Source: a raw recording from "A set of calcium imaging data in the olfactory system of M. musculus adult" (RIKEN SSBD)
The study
In vivo two-photon GCaMP imaging of the adult mouse olfactory system (sensory neuron cell bodies, their axon terminals in glomeruli, and mitral/tufted cells), collected to compare activity during nasal airflow and during odors at several dilutions.

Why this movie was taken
It is one of a series of odor trials. A living, tracheotomized mouse expresses GCaMP3 (brighter when calcium rises) in olfactory bulb mitral/tufted cells; that these are dendrites in glomeruli is inferred. The odor, read from the file label, is acetophenone 1:100, given for 12 s. Its onset was not recorded; about 55 s is inferred from sampled trials of the series. Artificial sniffing is inferred at one cycle per 0.6 s; there is no breathing trace. Both panels show the same 477 x 24 µm strip (0.66 µm per pixel, enlarged 3x). Top: fluorescence, fixed contrast, lightly smoothed. Bottom: dF/F against the 48-53 s mean, blurred by 4 µm: black no change, red +30%, yellow +80%, white +150% or more, blue -25%, cyan -50%. Each of the 268 frames averages 3 scans, 0.104 s apart, covering 48.0-75.8 s of an 81 s recording. No motion or bleaching correction.

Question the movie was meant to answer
Does calcium in different parts of the strip change around the odor exposure or with the sniff cycle, and if so where, when and in which direction?

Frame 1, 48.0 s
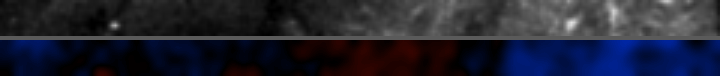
Mitral and tufted cells carry the olfactory bulb's output. Each typically sends one apical dendrite into a single glomerulus, where sensory axons sharing one odorant receptor release glutamate onto it. Depolarization and spiking let calcium into the dendrite, and GCaMP3 brightens, while periglomerular and other interneurons can hold the cells down. In other work, airflow alone can drive these neurons in time with breathing, because sensory neurons respond to pressure as well as odor. The trial therefore asks which parts of the strip follow the artificial sniffs, and which are excited or suppressed when acetophenone arrives, probably near 55 s.

The strip is now in its pre-odor state, and it is not uniform. One end holds dense, bright, tangled processes, probably the dendritic tufts of one or more glomeruli; a fainter fibrous patch lies next to it, and the far half is dim apart from one bright spot. Calcium in the brightest tuft region sits modestly below its own 48–53 s average, while the neighbouring patch sits slightly above. Such opposite offsets suggest that the neuropil regions fluctuate separately at rest, perhaps at different phases of the sniff cycle, but one frame cannot separate this from slow drift or small tissue movement.

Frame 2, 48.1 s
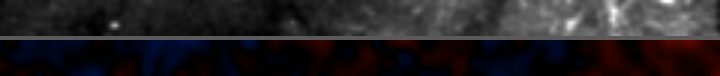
The bright tuft region swings from modestly below its 48–53 s average to level with it or slightly above within about 0.1 s, most strongly toward the outer end, and the processes brighten in place. If this is calcium, the likely cause is a brief burst of glutamate from sensory axons depolarizing the mitral/tufted dendrites together, as airflow-driven input could do before any odor arrives. The neighbouring fibrous patch loses most of its small excess, and the dim half shows only weak, scattered changes.

The opposite directions fit regions following different sniff phases, though the neighbour's change is only about 3% and a slight shift in focus could contribute. GCaMP3 blurs such timing but does not forbid it: in beating heart cells its signal decays in roughly 0.22–0.25 s [PMC4630588]. Bright structures hold their sideways positions, which does not exclude movement in depth. Recurrence every 0.6 s would support sniff timing. This mouse breathes through its trachea, so its own chest movement need not share that rhythm.

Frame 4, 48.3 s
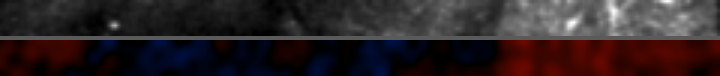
The rise in the bright tufts spreads through the whole dense region, as if mitral/tufted dendrites sharing the same input were depolarized together. Calcium signal climbs to roughly 10–15% above the 48–53 s average by about 48.2 s. By 48.3 s the outer tufts have already eased slightly, while the inner part beside the fibrous patch holds its gain. The increase stops sharply where the dense neuropil ends, probably a glomerular border, and the fibrous patch stays near or just below average. One glomerulus receiving a synchronous volley while its neighbour does not would give this pattern.

That broad, same-direction change within an anatomical boundary favours calcium over sideways movement, which should brighten one side of a process and darken the other. A shift in depth remains possible. The far dim end rises too, by about 3–5%, a little above its flicker, so airflow may weakly drive dendrites there as well. Acetophenone is probably still seconds away, so airflow or spontaneous input is the likelier drive.

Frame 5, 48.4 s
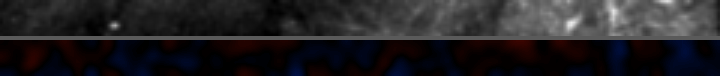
The dense dendritic tufts lose their shared rise almost as quickly as they gained it. Most of the region drops from roughly 7–9% above its 48–53 s average at 48.3 s to about level with it 0.1 s later. The outer end falls slightly below, and only the inner part beside the fibrous patch keeps a faint excess. The outer tufts had begun easing first, so the return seems to move inward, though that order rests on one or two frames.

A brief airflow-driven volley that ends, perhaps cut short by periglomerular inhibition, could produce such a pulse, and its length would fit within one 0.6 s sniff. A fall of this speed is compatible with calcium if the dendrites were tonically active before it, because GCaMP3 can decay in about a quarter of a second [PMC4630588]. Speed alone therefore does not separate calcium from a small movement in depth. The fibrous patch and dim half show only patchy flicker.

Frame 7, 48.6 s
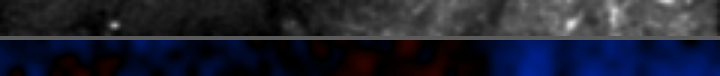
The mitral/tufted dendrites in the dense tufts swing into the low phase of what may be a sniff cycle. By 48.5 s the calcium signal across nearly the whole region falls to roughly 5–14% below its 48–53 s average, deepest in a small spot toward the outer end. By 48.6 s the outer tufts are already recovering slightly, while the inner tufts near the border are still falling, to about 10% below. Outer tufts have led the rise, fall and recovery, which hints at a phase lag between two dendritic groups, perhaps separate glomeruli.

The region was also low at 48.0 s, so this low comes about one 0.6 s sniff later. Airflow-driven excitation ending, with periglomerular inhibition deepening the pause, could explain it. One cycle is not proof, and a movement in depth remains possible. The fibrous patch stays near or slightly above average, so the drop is not a change in overall brightness; the dim half's faint dip is near flicker.

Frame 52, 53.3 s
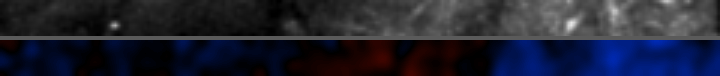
The mitral/tufted dendrites are still in their pre-odor rhythm: since 48.6 s the dense tufts have pulsed about eight more times at a steady 0.60 s spacing. In the latest cycle the calcium signal climbs from about 10–12% below the 48–53 s average to roughly 5–10% above it near 53.0–53.1 s, then returns to a similar low by 53.3 s. The swing is therefore recurrent, not a one-off burst. So regular a match to the artificial sniff, in a mouse that breathes through its trachea, fits airflow-driven input pulsing these glomeruli.

The outer tufts again lead, by about 0.03 s on average, strengthening the case for a small phase lag between dendritic groups. The far dim end follows the same rhythm weakly, by about 2–3% either way. The fibrous patch is faintly high when the tufts are low and below average at their peak, by 1–2%, so weak antiphase activity is plausible. A small focus shift driven by the nasal air pulses could also make opposite signs. No sustained change suggests that acetophenone has arrived.

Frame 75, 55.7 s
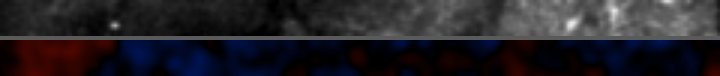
The mitral/tufted dendrites in the dense tufts keep their sniff-length rhythm until the very end of this interval, where acetophenone may just be starting to act. Their calcium signal bottoms about 10–15% below the 48–53 s average at 55.2 s and rises to roughly 8–11% above it at 55.4–55.5 s. The far dim end's rise at that moment is only its usual small sniff pulse, and the fibrous patch is again faintly high at the tufts' low and slightly low at their peak.

The last moment breaks the pattern in two places at once. At 55.7 s the tufts should have sunk about 10% below average but sit near level with it, so their excitation is already about 10% above what the rhythm predicts. The far dim end, beyond the bright spot, forms a coherent patch nearly 10% above average when its own weak rhythm should be low. A shared onset of sensory input to both territories near the inferred odor onset would explain this, but one frame cannot show persistence.

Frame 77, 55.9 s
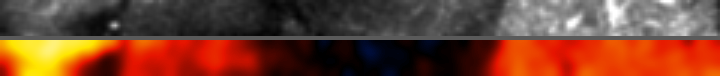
Acetophenone has very probably reached the bulb: mitral/tufted dendrites in at least three territories are strongly excited, two almost together and one later. The far dim end, hinted at by 55.7 s, jumps to roughly 50–70% above baseline by 55.8 s and 85–110% by 55.9 s, which supports reading that early patch as response onset. The dense tufts climb with it, to about 20% and then 35–40%, just when their rhythm predicted a low. The far end's response is larger, but scaled to that size the two rises coincide to within about half a frame. The dim stretch between the bright spot and the fibrous patch is silent at 55.8 s and joins only at 55.9 s, at about 25–30%.

Processes brighten in place and the rise far exceeds the earlier swings, so movement is an unlikely main cause. The sharp borders fit separate glomeruli, each driven by axons sharing one receptor. Higher receptor affinity or stronger input could put the far end and tufts ahead, with weaker input or periglomerular inhibition delaying the dim stretch. The fibrous patch is still near baseline; clear suppression is not visible.

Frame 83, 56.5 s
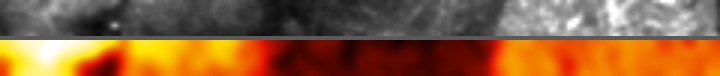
Acetophenone's excitation now persists through a full sniff, while each mitral/tufted territory follows its own time course. The dim stretch between the bright spot and the fibrous patch climbs from 25–30% to about 80% above baseline by 56.2 s, then eases to roughly 60–65%. The far end holds its gain and builds toward 150% at its brightest core, with a shallow dip near 56.3 s.

The dense tufts show the sniff rhythm riding on a raised level: about 50–55% at 56.0–56.1 s, 33–37% at 56.3 s, then recovery to about 50% by 56.5 s. The far end's dip coincides with theirs, whereas the dim stretch is high at that moment and falls as they recover. Odor-evoked glutamate probably sustains depolarization while each sniff modulates it, though a small focus shift could add to the tufts' swing.

The fibrous patch gains weakly and late, reaching about 15% near 56.2–56.3 s before easing. Weaker input or delaying inhibition could explain this, as could scattered light from active neighbours.

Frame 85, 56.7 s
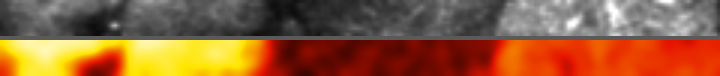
Acetophenone's excitation is now sniff-patterned in every responding territory, and they fall into two opposed groups. Mitral/tufted dendrites in the dim stretch between the bright spot and the fibrous patch recover from about 60–65% above baseline to roughly 90% by 56.7 s, about one sniff after their 56.2 s high. The dense tufts meanwhile drop from about 50% to about 40%, and the far end falls with them, its core easing from about 120% to just over 100%. Receptor inputs or local inhibition probably set different phases within the sniff; a depth shift could add to the tufts' fall but hardly explains so large a rise in the dim stretch.

The far end stays strongly active, so its sniff modulation rides on a large sustained drive. The fibrous patch rises weakly, from about 10% to 14%, while the tufts fall. That argues against scattered light from the tufts, but spillover from the dim stretch or a focus shift remains possible.

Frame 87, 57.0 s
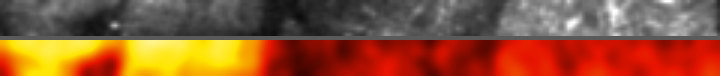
Sniff modulation now moves the dense tufts and far end one way, and the fibrous patch the other, while acetophenone's excitation continues. The tufts' mitral/tufted dendrites reach their low at about 56.9 s, one sniff after the 56.3 s low, and begin a slight recovery by 57.0 s. This trough is about 25% above baseline rather than 33–37%, so net drive may be weakening through receptor adaptation or growing inhibition, though one cycle cannot establish a trend.

The fibrous patch gains at the tufts' low, reaching about 22% overall and more in individual processes at 56.9 s before easing. Its previous high was also one sniff earlier, which supports out-of-phase input. However, its fibres stand out more and both regions turn mottled together, as a small focus shift would produce, so I would not call this antiphase firing yet.

The dim stretch peaks at about 90% at 56.9 s and eases to about 80% by 57.0 s. The far end's core is down at about 85–100%; this is the low of its sniff swing, although it is also below the trough one sniff earlier, and it remains strongly driven.

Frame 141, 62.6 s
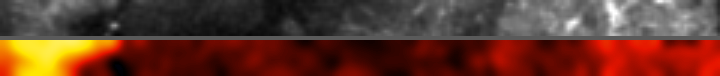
Acetophenone's excitation is now confined mainly to one territory. The dim stretch's mitral/tufted dendrites fell steadily, sniff by sniff, from peaks near 70% at 57.5 s to about 30% by 60 s and only 20% near 62.3 s, with about 10% left between. The far end still peaks at 80–100%, so odor probably remains present and the loss is local. The dim stretch's receptors may have adapted, or inhibition of axon terminals and dendrites may have grown, while the far end's stronger input holds.

The far end's sustained level has also sunk, but its sniff swing has kept its size: its core falls to about 45–50% at 62.3–62.4 s and returns to 80% by 62.6 s, a swing as large as that near 57.5 s. The steady part of the drive has therefore declined while each sniff adds as much as before. The dense tufts swing with it, from about 5% below baseline to 15% above in their inner part and 25% in their outer part; their odor-raised level has largely decayed. Inner and outer tufts now turn together, the inner part simply sitting lower, so the small outer lead seen before odor has gone.

The dim stretch and fibrous patch peak weakly at the tufts' low, as they have in sniff after sniff since onset. Out-of-phase input fits, though a small focus shift could contribute to the fibrous patch.

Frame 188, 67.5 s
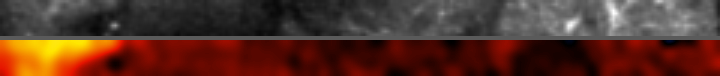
Acetophenone's excitation has settled into a sniff-locked plateau, held mainly by the far end's mitral/tufted dendrites. Their peaks have eased only a little since 62.6 s, to about 70–85% above baseline, while the trough at 67.1–67.2 s reaches about 40%, somewhat lower than before. Receptor adaptation or stronger inhibition between sniffs could thin the sustained component, while each odor-laden inhalation still restores most of the response. Nothing yet shows that odor has left, although a 12 s exposure should end about now.

The dense tufts swing from about 6–8% below baseline to 14% above in their inner part and 23% in their outer part. Their lows are close to the pre-odor rhythm, and the outer peaks stand above it. Inner and outer parts turn together. Both turn slightly before the far end, by about 0.05 s averaged over these sniffs, so the territories probably keep separate sniff phases.

The dim stretch remains at about 13–20% and, with the fibrous patch, peaks weakly during the tufts' low. That opposition has persisted in every sniff, but a focus shift still cannot be excluded for the fibrous patch.

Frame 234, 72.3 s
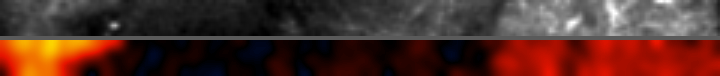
The far end's excitation collapses and then returns, which probably marks the end of acetophenone delivery. After its last full peak at 67.3 s the far end misses a sniff. Its core decays from about 70% to 7–8% above baseline by 68.3–68.4 s, nearly silent about 12.5 s after the response began. The dense tufts keep pulsing through the gap, peaking at 67.9 and 68.5 s, so nasal airflow probably continued while odor drive was lost. The dim stretch moves the other way, holding 20–28% until about 68.5 s before falling. Release from inhibition at odor offset could do this; interneurons around glomeruli can signal offset in other work [PMC3578271].

Sniff-locked excitation resumes at 68.5 s, but mainly where it was strongest. The far end's core again peaks at 55–65% between 69 and 71 s and 50–55% at 72.3 s, with troughs of about 27–35%. It pulsed only weakly before odor, so acetophenone probably lingers in the airway or mucus, or leaks back after the switch. Recovery with each sniff fits renewed input better than a slowly fading calcium tail.

The dim stretch has returned to baseline. The dense tufts now swing from near or slightly below baseline to 25–30% above, exceeding their pre-odor peaks, perhaps because inhibition eases as other territories quieten. They still turn about 0.06 s before the far end, and the fibrous patch remains weakly opposed, at about 8–12% during their low.

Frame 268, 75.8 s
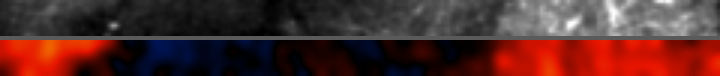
Acetophenone's excitation is finally fading at the far end, while each sniff still drives it. Its mitral/tufted dendrites lose a little with each sniff, now peaking at about 55–60% above baseline in the core at 75.2 s and falling to 20–25% at 75.6 s, both clearly below 72.3 s. Loss of peak and trough together fits residual odor clearing, with receptor adaptation possibly adding to it.

The dense tufts do not fade with it: they swing from about baseline at 75.5 s to 25–30% above by 75.7 s, still turning slightly before the far end. Their peaks stay above the pre-odor rhythm, perhaps from reduced inhibition or lingering odor, although so quick a rise leaves room for a small focus shift.

The dim stretch beside the bright spot has sat slightly below its baseline since about 73 s, by 1–5%. It sat 3–4% low at 54–55 s too, before any odor, so slow drift of dim tissue explains this as well as post-excitatory inhibition does. The fibrous patch again peaks weakly, at about 6%, during the tufts' low.

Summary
Mitral/tufted dendrites receive glutamate from sensory axons in glomeruli, while local interneurons restrain them. Before odor, the dense tufts swung about ±10–12% around baseline every 0.60 s, consistent with airflow-driven input, and the far end followed weakly, by 2–3%. At 55.7–55.9 s acetophenone very probably arrived. The far end and dense tufts rose almost together, the far end reaching about 100% by 55.9 s and near 150% at its core by 56.5 s; the dim stretch followed 0.15–0.2 s later. The tufts' raised level and the dim stretch's response, about 90% at its peak, had largely decayed by 62.6 s, probably through adaptation or inhibition. The far end's sustained level sank too, but its sniff swing kept nearly the same size.

After its last full peak at 67.3 s the far end's signal collapsed, nearly reaching baseline at 68.2–68.4 s, before sniff-locked excitation resumed at 68.5 s. The tufts kept pulsing through this gap and the dim stretch rose to 20–28%. The gap falls about 12.5 s after response onset and recurs at that delay in three other trials of the series, so it probably marks odor offset. The far end's later response weakened, with core peaks of 55–60% by 75.2 s, while the tufts pulsed more strongly than before odor.

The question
The movie answers the question clearly for odor excitation and well for sniffing. Three territories rise from 55.7–55.9 s: the far end most and longest, the dense tufts moderately, and the dim stretch strongly but transiently. The fibrous patch gains only weakly and about 0.4 s late. Sniff-period swings occur throughout in the tufts, weakly in the far end before odor, and strongly there during and after it. The fibrous patch runs opposite in sign to the tufts throughout, by 1–5%, and the dim stretch does so while it responds to odor.

The 0.60 s rhythm fits the artificial sniff, and the mouse breathes through its trachea, so breathing is an unlikely cause. A separate sideways jitter near 2.6 Hz, perhaps breathing or pulse, barely changes tuft brightness, and sideways movement at the sniff rate is no more than about 0.1 µm. Small sniff-driven focus shifts cannot be excluded, especially for the weak antiphase of the fibrous patch. No strong odor suppression appears; the dim stretch's late dip is no deeper than its pre-odor drift.

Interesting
1. The far end pauses at about 68 s, then resumes. Because the tufts kept their sniff rhythm, airflow probably continued. Odor may have stopped and then returned as residue or leakage, or odor offset may have triggered inhibition. The dim stretch's simultaneous rise could be a release from inhibition. I am confident of the pause, which repeats across trials, but not of its cause. Recording airflow and odor concentration, with blank-valve trials, would separate these.

2. The dim stretch loses most of its response within about 6 s while the far end persists. This could reflect receptor-specific adaptation or glomerulus-specific inhibition. In other work, glutamate input itself adapts in some glomeruli and not others, in step with the dendrites' calcium [PMC8059884], which favours a difference in sensory input. I am confident of the difference but unsure of the mechanism. Imaging sensory terminals in the same glomeruli, at several dilutions and with GABA receptors blocked, would test it.

3. Before odor the inner tufts lag the outer tufts by about 0.03 s; during odor the lag vanishes, while the far end's lag behind the tufts grows from about 0.03 to 0.05 s. The same changes appear in three other trials. Odor may shift sniff phase within or between glomeruli. My confidence is moderate that the lags change and low about why, because they are shorter than a frame and indicator kinetics differ with signal size. Faster imaging with a calcium-insensitive red marker, aligned to airflow over many sniffs, would test it.

